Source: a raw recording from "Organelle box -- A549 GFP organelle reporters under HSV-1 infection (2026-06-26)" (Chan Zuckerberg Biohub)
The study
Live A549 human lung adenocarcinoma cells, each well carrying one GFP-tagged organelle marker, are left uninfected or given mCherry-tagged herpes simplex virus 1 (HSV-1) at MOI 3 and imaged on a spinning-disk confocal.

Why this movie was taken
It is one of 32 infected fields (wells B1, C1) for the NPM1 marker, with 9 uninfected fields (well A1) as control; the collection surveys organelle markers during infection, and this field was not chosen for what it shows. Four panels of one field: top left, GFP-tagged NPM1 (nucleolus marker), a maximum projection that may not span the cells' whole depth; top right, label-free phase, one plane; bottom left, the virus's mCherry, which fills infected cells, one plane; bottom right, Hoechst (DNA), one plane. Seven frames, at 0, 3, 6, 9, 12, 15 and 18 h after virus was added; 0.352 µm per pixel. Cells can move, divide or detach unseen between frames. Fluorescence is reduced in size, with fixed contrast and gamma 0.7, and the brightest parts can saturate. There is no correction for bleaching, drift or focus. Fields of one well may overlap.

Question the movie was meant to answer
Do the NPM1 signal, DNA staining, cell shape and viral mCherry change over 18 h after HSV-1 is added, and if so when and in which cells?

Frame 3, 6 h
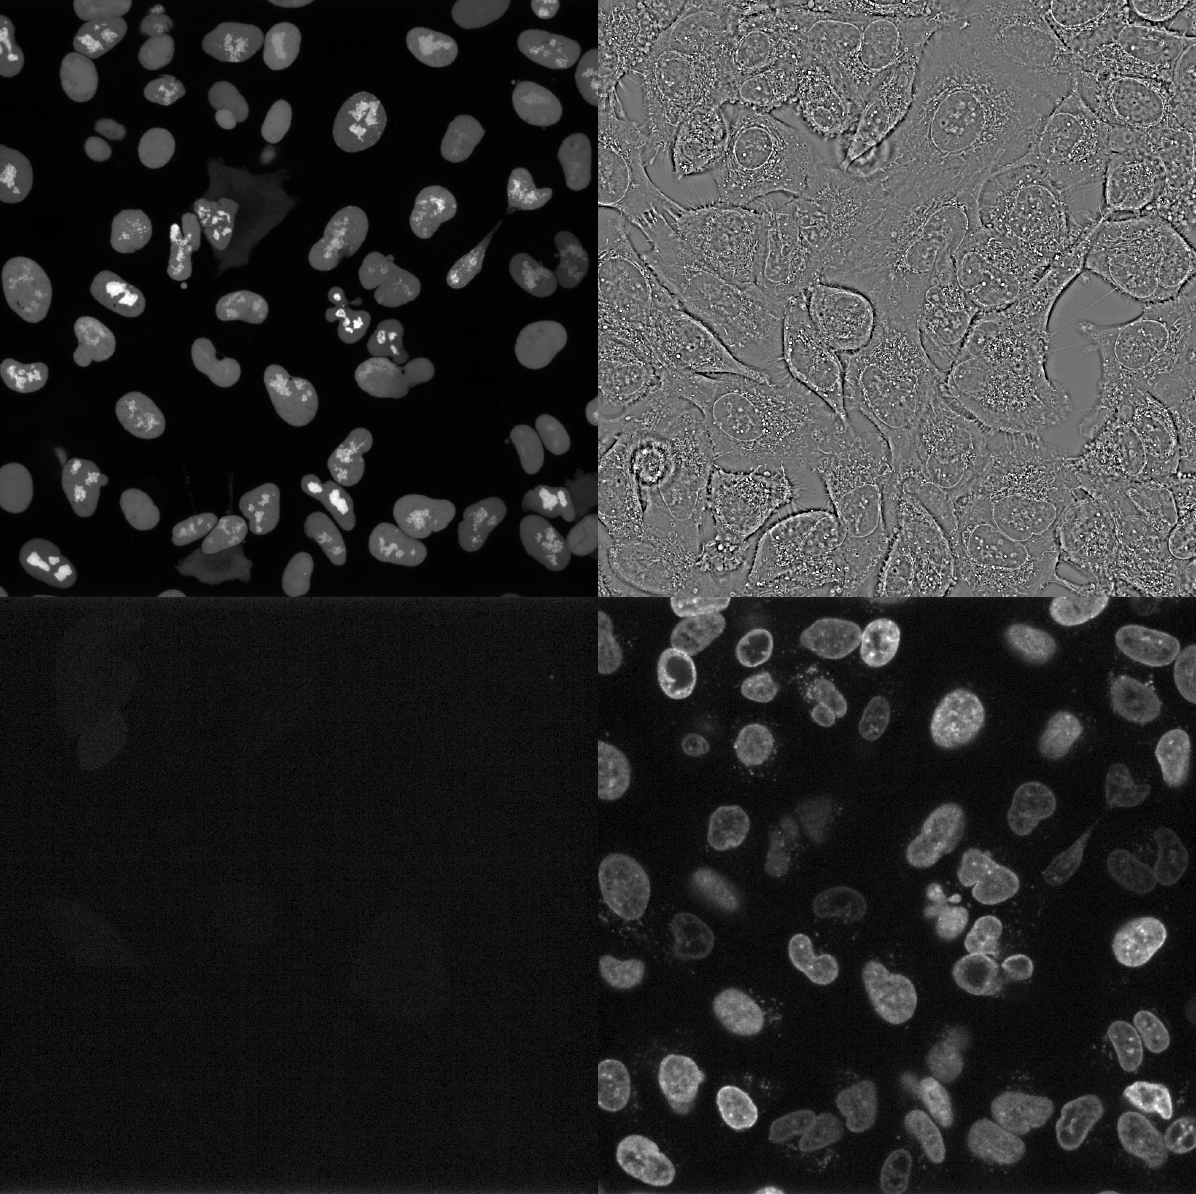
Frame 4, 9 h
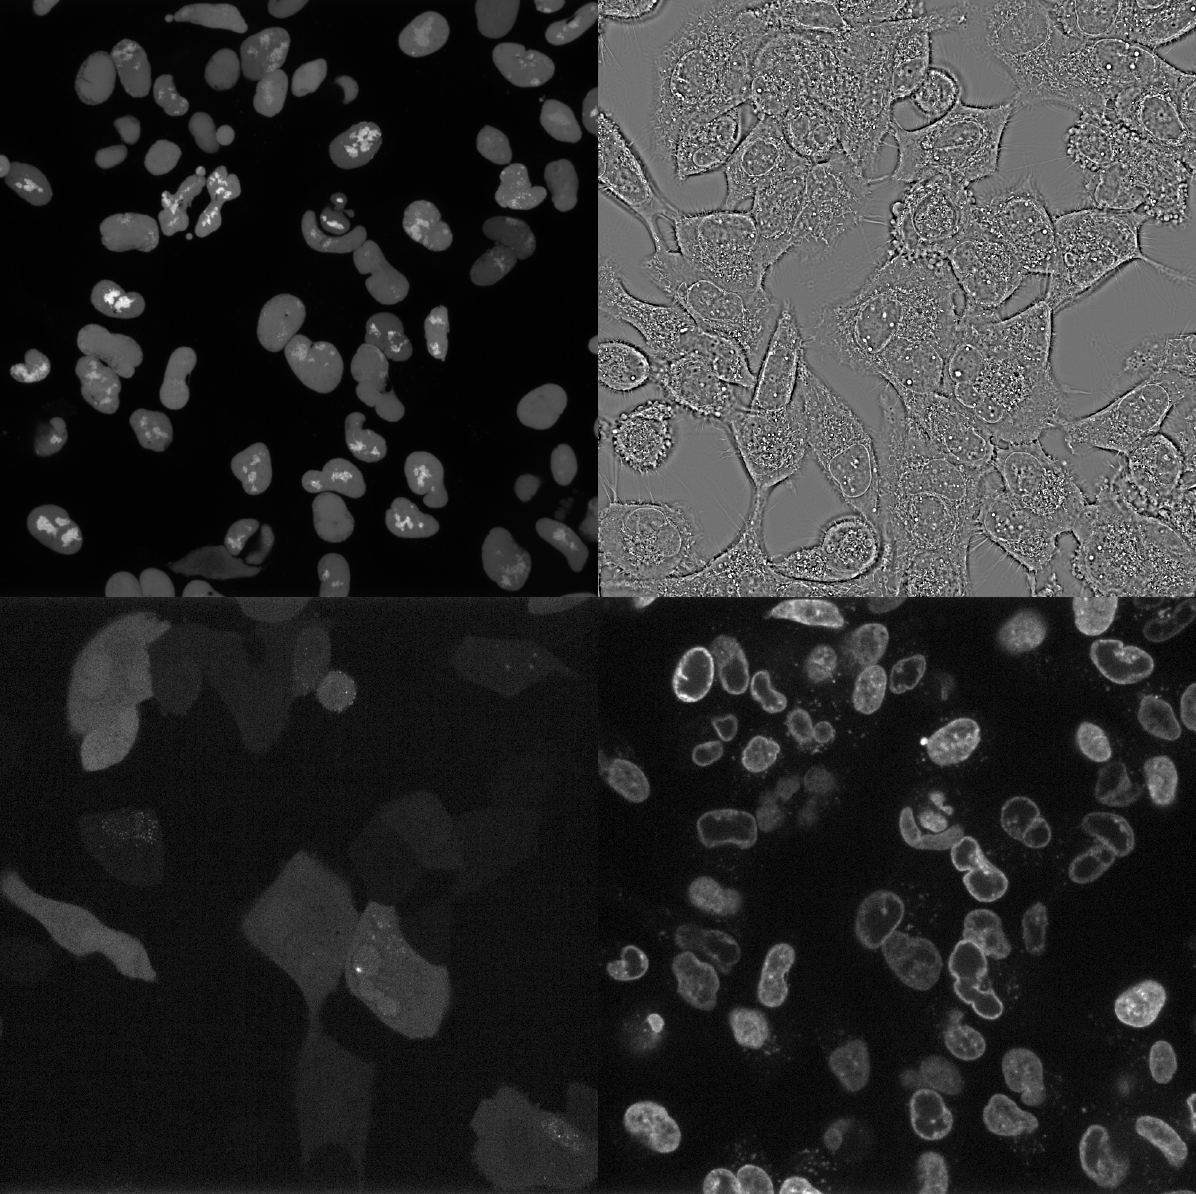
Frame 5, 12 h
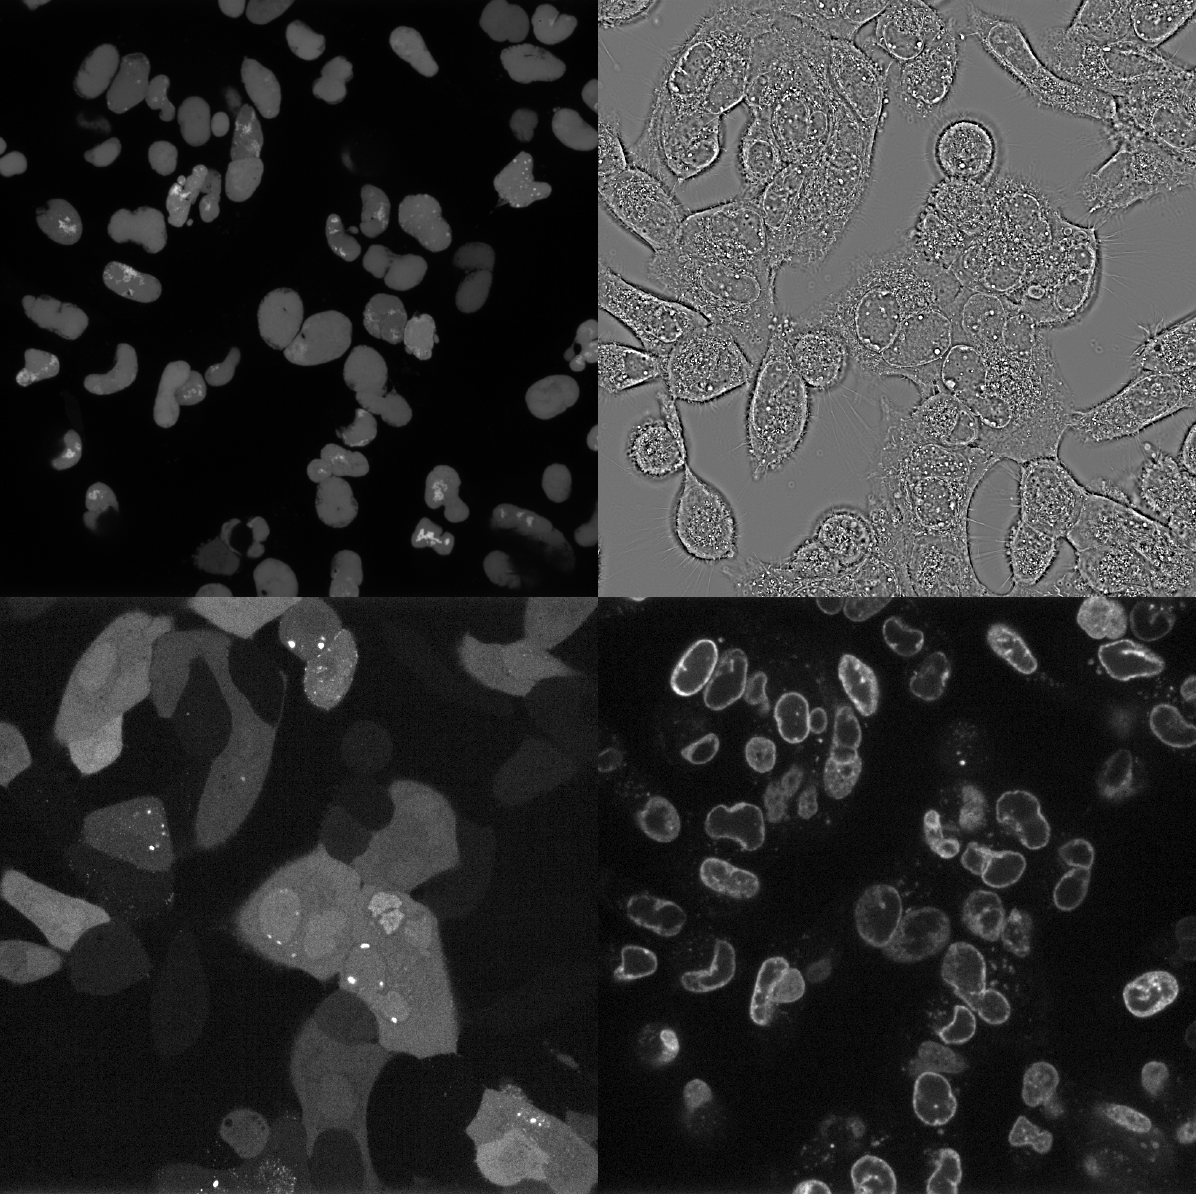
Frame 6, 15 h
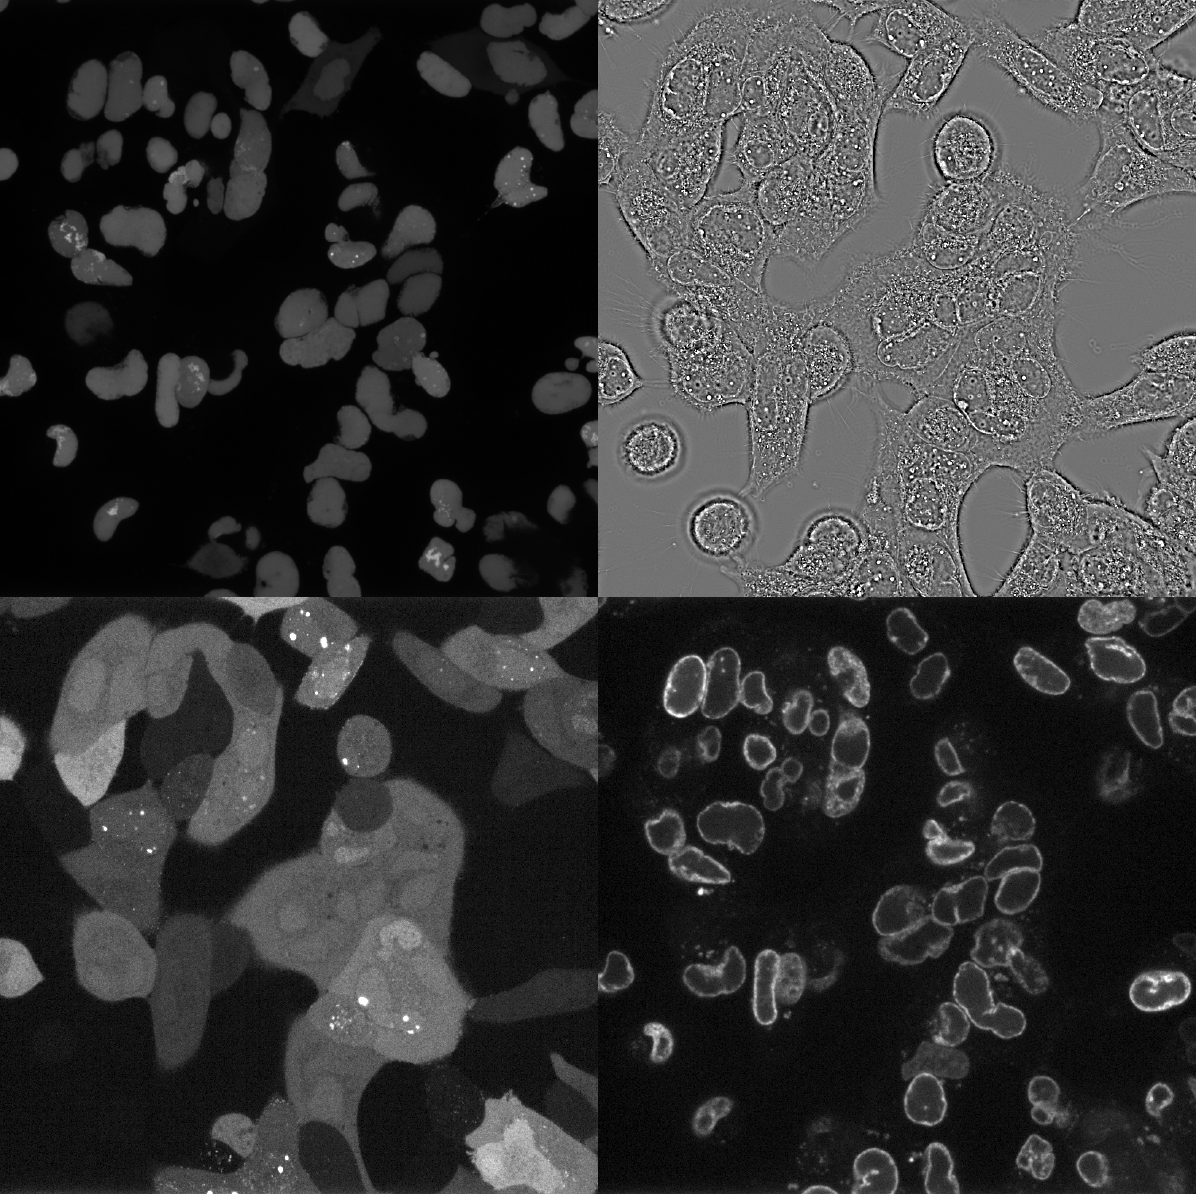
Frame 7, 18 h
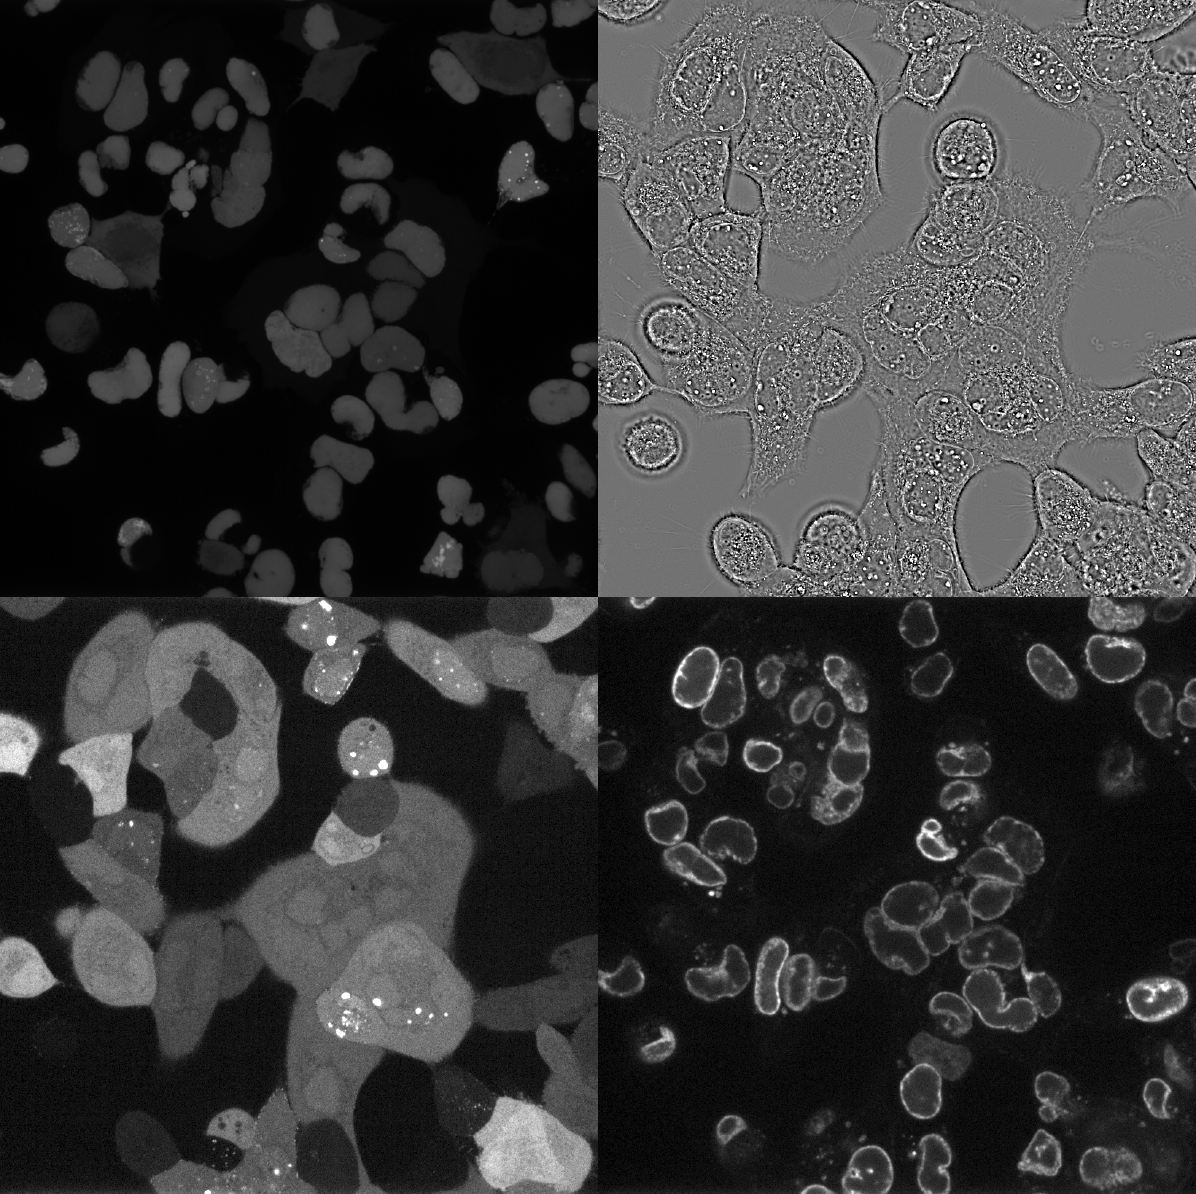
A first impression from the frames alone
Infected neighbours appear to merge into one multinucleate cell. Neighbours with different mCherry levels at 12 h form one even area around several nuclei at 15 h. The brighter partner dimmed by about a fifth, the dimmer one rose, and the shared level held at 18 h, while most infected cells only brightened. Mixing of cytoplasm explains this better than parallel expression. HSV-1 glycoproteins can fuse membranes, but extensive syncytium formation is usually a property of particular strains, glycoprotein variants or cell types, so it deserves a check here. Overlap or a change in cell height remains possible.

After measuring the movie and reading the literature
Three herpes-infected lung cells appear to fuse
In one field, three touching herpes-infected lung cells with clearly different amounts of red marker became one even, many-nucleus area between 12 and 15 hours, and by 18 hours a second (green) protein filled the same outline, which is best explained by cell fusion, although no membrane was labelled.

The decisive tests, a membrane label, photobleaching and a block of viral glycoproteins, cannot be run on these data, and uninfected wells carry no mCherry, so they cannot show that mixing is absent without virus. What follows is one event in three cells, with a weaker repeat.

Herpes simplex virus can fuse neighbouring cells through its surface glycoproteins. At 12 h three touching cells differ: cytoplasmic mCherry 222, 152 and 24, with resolved borders. At 15 h their joint area reads 198-216, at 18 h 204-225, and the borders are gone; the same line measurement still finds the border to a brighter cell beside them. Total marker rose 30%, against 29% in that neighbour, as expected from pooling plus continued synthesis. Two nuclei with low NPM1, earlier in the dim cell, now lie among the others.

How special is this? I scored 13 contact pairs in the field; 12 were unequal at 12 h, and only these two contacts reached 0.95 or more at both 15 and 18 h. Several measurements counsel caution. Three other unequal pairs matched in one frame only, and one pair equal at 12 h later parted. Other dim cells also rose 5-10-fold. The bright partner fell by 0-14%, not a fifth. So mCherry alone is not enough.

The second protein helps. At 18 h NPM1-GFP leaked into the cytoplasm fills the joint area evenly (6.5-9.2) and stops at the cell beside it (2.8) and at a lower cell (1.2) whose mCherry happens to match. This rests on one frame. GFP is a maximum projection and mCherry a single plane, so a thin cell spread beneath others could imitate part of it; agreement of both channels and the nuclei make that unlikely, and no averaging was involved. The 3 h gaps hide the event itself. I put cytoplasmic continuity at about 88% and a viral cause, which is inference, at about 75%.

Of three other infected movies, one (field_B_1_11, another well) shows borders disappearing as dim cells reach their host's level, in mCherry only; GFP haze is absent there, so the second test says nothing. Field_C_1_8 has multinucleate areas but no merger caught, and field_B_1_13 no clear one. Nuclear clusters did not separate infected from control fields.

No paper comes with the record, which names no strain. The nearest paper opened, PMC10675736, shows strain-dependent HSV-1 syncytia in fixed Vero cells. What is left as new is small: a live view of contents evening out in A549 cells. Its practical use is a warning that some 'single cells' in this dataset may be syncytia.

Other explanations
1. Separate cells with levels matching by chance (about 5%). For: single-frame matches occur; other dim cells rose 5-10-fold from 12 to 15 h. Against: only L-U and U-D matched at both later frames (2 of 12); among 153 pairs of field-wide reference values 1 matched within 8% at both frames, and that pair is S and its neighbour Bsub, itself a possible fusion; GFP is even too.

2. Overlap, hidden or spread cell, change of height (about 5%). For: one mCherry plane; GFP is a maximum projection, so one thin leaky cell spread below the others could give an even haze; 3 h gaps. Against: even level in two channels acquired differently, and D-like nuclei with no low-intensity patch around them.

3. Bridges or nanotubes without fusion (about 2%). Against: full equalisation, intermingled nuclei.

4. One cell multinucleate from the start (under 1% for L/U/D). For other cells this is real: a nuclear cluster exists in a control at 0 h. Against: separate levels and borders at 12 h.

5. True fusion not driven by virus (about 13%): cannot be excluded because controls carry no mCherry.

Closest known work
Nearest opened: PMC10675736 (passages). Two HSV-1 isolates: HB94 strongly fuses cells with nuclei gathered together, HN19 only in small part. Same: HSV-1 syncytia, strain dependence. Differs: fixed Vero cells, 24 h, MOI 0.01, ZO-1 stain; no live mixing of contents. Left as new: only the live record of marker levels evening out in A549 cells, in one event plus one mCherry-only repeat.

PMC5962101 (opened, passages): four HSV-1 genes whose mutation makes cells fuse; wild-type virus forms syncytia with salubrinal; PTP1B needed. Differs: Vero, HaCaT and others; my search of its text for A549 found nothing.
PMC13556964 (opened, passages): review of syncytium-forming HSV-1. Differs: no match for A549.
PMC12499918 (opened, passages): evolution of syncytial HSV-1 in Vero cells.
PMC3698045 (opened): HSV-1 GFP-UL46 in A549 and Vero; no syncytium passage found.
PMC13011426, PMC7948757: opened by keyword, no syncytium match.
PMC4431828 (abstract only): varicella-zoster virus is fusogenic, and GFP and other proteins pass into axons; other virus, other cells.

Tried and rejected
Touching-nucleus clusters: do not separate infected from control (C_1_8 already 18 of 62 at 0 h; controls 6 and 9 nuclei at 18 h). Equal mCherry in one frame as proof: rejected, 4 pairs matched in one frame and then separated or disagreed in GFP. GFP discs that hit nuclei replaced by nuclei-masked regions. Cell B as a partner: rejected at 18 h, GFP 1.2 vs 7.8 despite mCherry 0.98. S-Bsub (0.34, 0.82, 0.91) and arch-c255 (0.10, 0.61, 0.74): left undecided. GFP as second test in field_B_1_11: uninformative, and its 'round' ROI missed the cell at 15-18 h and was not used. Registration for frames 2-3 failed and was not used. Phase is too granular to score membranes.

